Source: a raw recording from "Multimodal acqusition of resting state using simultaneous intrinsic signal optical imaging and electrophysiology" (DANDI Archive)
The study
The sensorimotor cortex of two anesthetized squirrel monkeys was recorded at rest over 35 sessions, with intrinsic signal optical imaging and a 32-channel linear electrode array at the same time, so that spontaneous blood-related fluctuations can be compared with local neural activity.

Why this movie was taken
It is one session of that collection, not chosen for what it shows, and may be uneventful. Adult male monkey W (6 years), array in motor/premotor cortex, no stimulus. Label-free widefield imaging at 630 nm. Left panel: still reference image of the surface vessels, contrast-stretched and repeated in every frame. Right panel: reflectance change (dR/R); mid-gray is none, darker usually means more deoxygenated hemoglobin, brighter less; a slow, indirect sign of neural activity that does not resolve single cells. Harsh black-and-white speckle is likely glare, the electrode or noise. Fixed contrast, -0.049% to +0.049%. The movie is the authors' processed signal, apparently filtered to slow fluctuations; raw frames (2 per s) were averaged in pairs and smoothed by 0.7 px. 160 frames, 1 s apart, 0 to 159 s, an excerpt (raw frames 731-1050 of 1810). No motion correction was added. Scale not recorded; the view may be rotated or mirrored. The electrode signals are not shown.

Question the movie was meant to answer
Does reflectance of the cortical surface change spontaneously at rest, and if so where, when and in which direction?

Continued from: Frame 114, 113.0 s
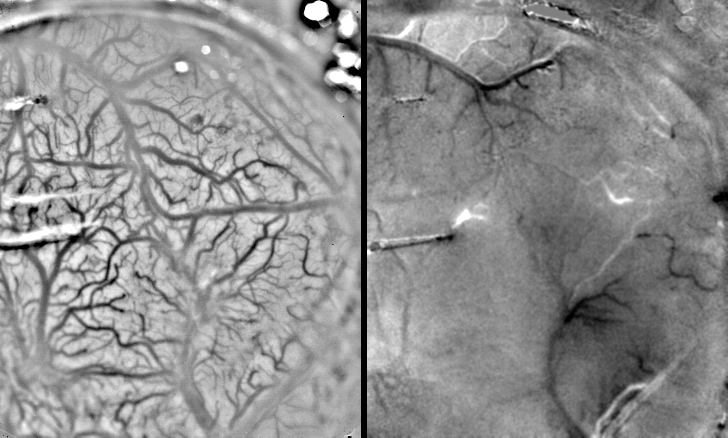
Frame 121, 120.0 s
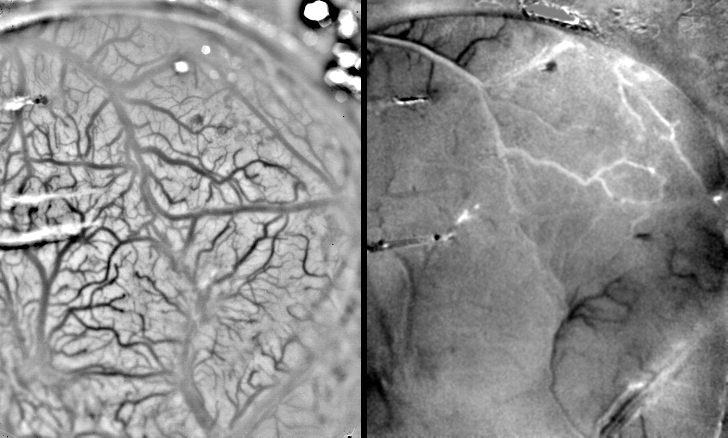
The cortex is clearing the upper trunk's darkening by filling its tributary with oxygen-richer blood. The inner vein's outer loop is already bright at 113 s. Brightness then strengthens toward the trunk, reaches it by 118 s, and continues along the core of the upper trunk by 119-120 s, at first between edges that are still dark. This outer-to-inner order fits drainage, and a fresh stream running between darker ones supports a venous trunk that drains toward its upper end. The marginal vein brightens with its surrounding tissue from 118 s.

Inside the lower collecting vessel's curve, dark tissue lightens from 114 to 116 s while the vessel stays dark, again lagging, and the bright straight branch above it fades.

Below the electrode, the converging veins and a patch of tissue beside them both turn dark near 115 s, and the patch is darkest at about 118 s. Their near-simultaneous onset does not show which feeds which.

Beyond the trunk, tissue turns from saturated bright to dark as the trunk brightens, probably because the two sides have separate supply and drainage.

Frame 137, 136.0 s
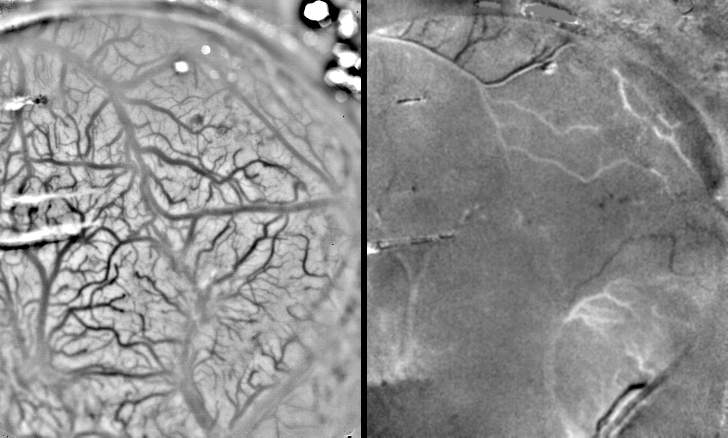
The cortex is emptying its inner vein of oxygen-rich blood and exchanging the two streams that meet at the lower collecting vessel. The inner vein and trunk stay bright to about 130 s, although the outer loop's lower limb fades earlier; the vein then weakens, and by 136 s only a thin bright trace remains, as expected if the fresh supply has slackened. The smaller vein above it, bright first in its outer segment, brightens to the trunk by 136 s, again an inward drainage order.

At the collecting vessel, tributaries inside the curve turn from dark to bright between 125 and 133 s. The hooked straight branch instead darkens at its outer end by 131 s and down to the junction by 136 s. This reverses the pairing at 113 s and strengthens the idea that the two branches drain separate tissue.

Below the electrode, the dark patch clears at 122-124 s, forms again with its darkest point near 129 s, and is slightly bright by 136 s, with the converging veins bright too. Beyond the trunk, tributaries flip from saturated bright to dark by 131 s while the trunk beside them stays bright, again as a distinct stream.

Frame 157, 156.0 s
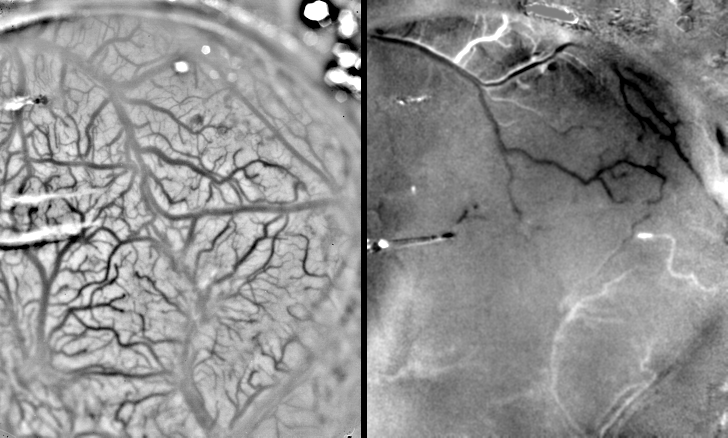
The cortex is sending deoxygenated blood inward from the outer loop of the inner vein. The vein loses its brightness by 139 s and the loop's lower limb darkens between 139 and 146 s, while the course near the trunk stays neutral or faintly bright. The main course then begins to darken at 149-150 s almost together along its length, deepest in its outer part; by 153 s the dark signal is continuous to the trunk, and by 156 s the trunk is dark too. Loop before trunk fits drainage, but the near-simultaneous main course, and a trunk dark above the junction, imply other tributaries or dilation.

At the margin, outer tissue is dark at 139 s and the vein's outer limb with it, darkest near 141 s. The inner arm of the fork stays bright until about 146 s, then the whole fork becomes thick and dark by 153 s with the tissue touching it, as outer tissue turns bright. A gap of 10 s or more between outer tissue and fork is long for blood simply passing between them, so they are probably separate beds.

On the lower side, tissue inside the collecting vessel's curve is brightest near 146-149 s, then fades while the vessel stays bright. The hooked branch flips from dark to bright, strongest in its outer part, so oxygen-richer blood is probably reaching it. With the frame average removed, these opposite neighbours show differing beds but do not exclude a systemic drive.

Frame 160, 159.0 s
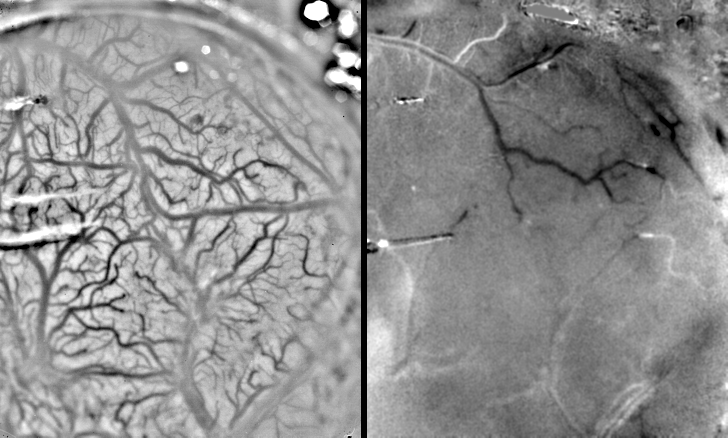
The cortex is starting to wash deoxygenated blood out of the inner vein from its far end. The outer loop's last limb fades by 158-159 s, while the vein's main course and the trunk just above their junction stay dark or deepen. Upstream clearing before downstream is the order expected of drainage toward the trunk. Farther along, toward its upper end, the trunk loses its darkness and becomes light-edged, so other tributaries are probably adding fresher blood there. The bright tributary beyond the trunk weakens at the same time, and the branch at the bend loses its bright edge, as neighbouring streams change together; a diameter change could contribute.

The marginal vein's dark fork thins. The lower collecting vessel and hooked branch lose brightness, while the converging veins below the electrode brighten.

Over the whole excerpt, resting cortex shows spontaneous reflectance swings in both directions, often opposite in neighbouring drainage territories. Those swings are measured relative to a frame-wide average that is held constant, and only variations lasting about 10 to 100 s are present, so uniform systemic changes and faster events cannot be seen. Vasomotion, neural drive and unevenly arriving systemic input remain unseparated without the electrode signals.

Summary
Resting cortex continually shifts the balance between oxygen supply and use. At 630 nm this appears mainly as deoxyhemoglobin changing in tissue and surface veins. Here, swings lasting roughly ten seconds or more ran through separate drainage territories. The inner vein was bright at 0 s, dark by 28-31 s, bright around 113-130 s and dark again by 153-159 s, while neighbouring veins often went the opposite way. Veins mostly changed in step with the tissue touching them, within about 1 s. The clearest average lead of tissue over vein is about 1 s, at the lower collecting vessel; longer leads occurred only in single episodes, and the outer marginal tissue did not predict the marginal fork. The upper trunk behaves as a vein draining toward its upper end: tributary signals enter it and continue as parallel, unmixed lanes on that side of each junction. Some sequences ran against drainage, notably darkening that spread from the trunk's upper end, so vessel tone, volume or tissue beds changing in turn also contribute. Vessel type and flow were not measured directly.

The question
Partly answered. Relative reflectance changed without a stimulus throughout the excerpt, in both directions, in tissue and especially along surface vessels. The inner vein is the clearest case: bright at 0 s, dark at 31 s, and strongly dark with the trunk at 159 s. At 71 s the marginal vein was dark while the upper collecting vessel was bright; at 104 s the deoxygenated signal lay around the lower junction. The average of the panel is held near zero in every frame, so a uniform systemic change would be invisible and opposing territories are partly built in. Almost all variation lies between 0.01 and 0.1 Hz, so the rhythm is set at least partly by filtering. Vasomotion, neural activity and uneven systemic input remain possible causes. Small sideways movement explains little of the vessel contrast.

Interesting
1. Tributary signals stay in separate lanes along the upper trunk (13-16, 77-78, 98, 118-120 and 156 s), and one tributary's signal appears only on the upper-end side of where it joins. This could be unmixed streams of differently oxygenated venous blood, which would reveal flow direction without a tracer. Confidence is moderate to high for the lanes, moderate for the direction. Test with laser speckle or a fluorescent tracer.

2. Tributaries meeting at the lower collecting vessel carry opposite signals, and the pairing reverses between 113 and 136 s. They may drain separate tissue whose oxygenation swings out of phase. Confidence is moderate for the reversal, low for the cause. Test with two-wavelength oximetry on data that keep the global average, plus electrodes in both territories.

3. Darkening repeatedly spreads from the trunk's upper end (20-28, 57-71, 106-113 s), reaching the electrode tip about 5 s after the upper trunk at 62-67 s. This opposes the probable drainage, so it could be a travelling change in vessel tone or volume, or tissue deoxygenating in sequence. Confidence is moderate for the order at 62-67 s, low for the cause. Test with an isosbestic wavelength for blood volume, diameter tracking, and blood pressure and breathing records.

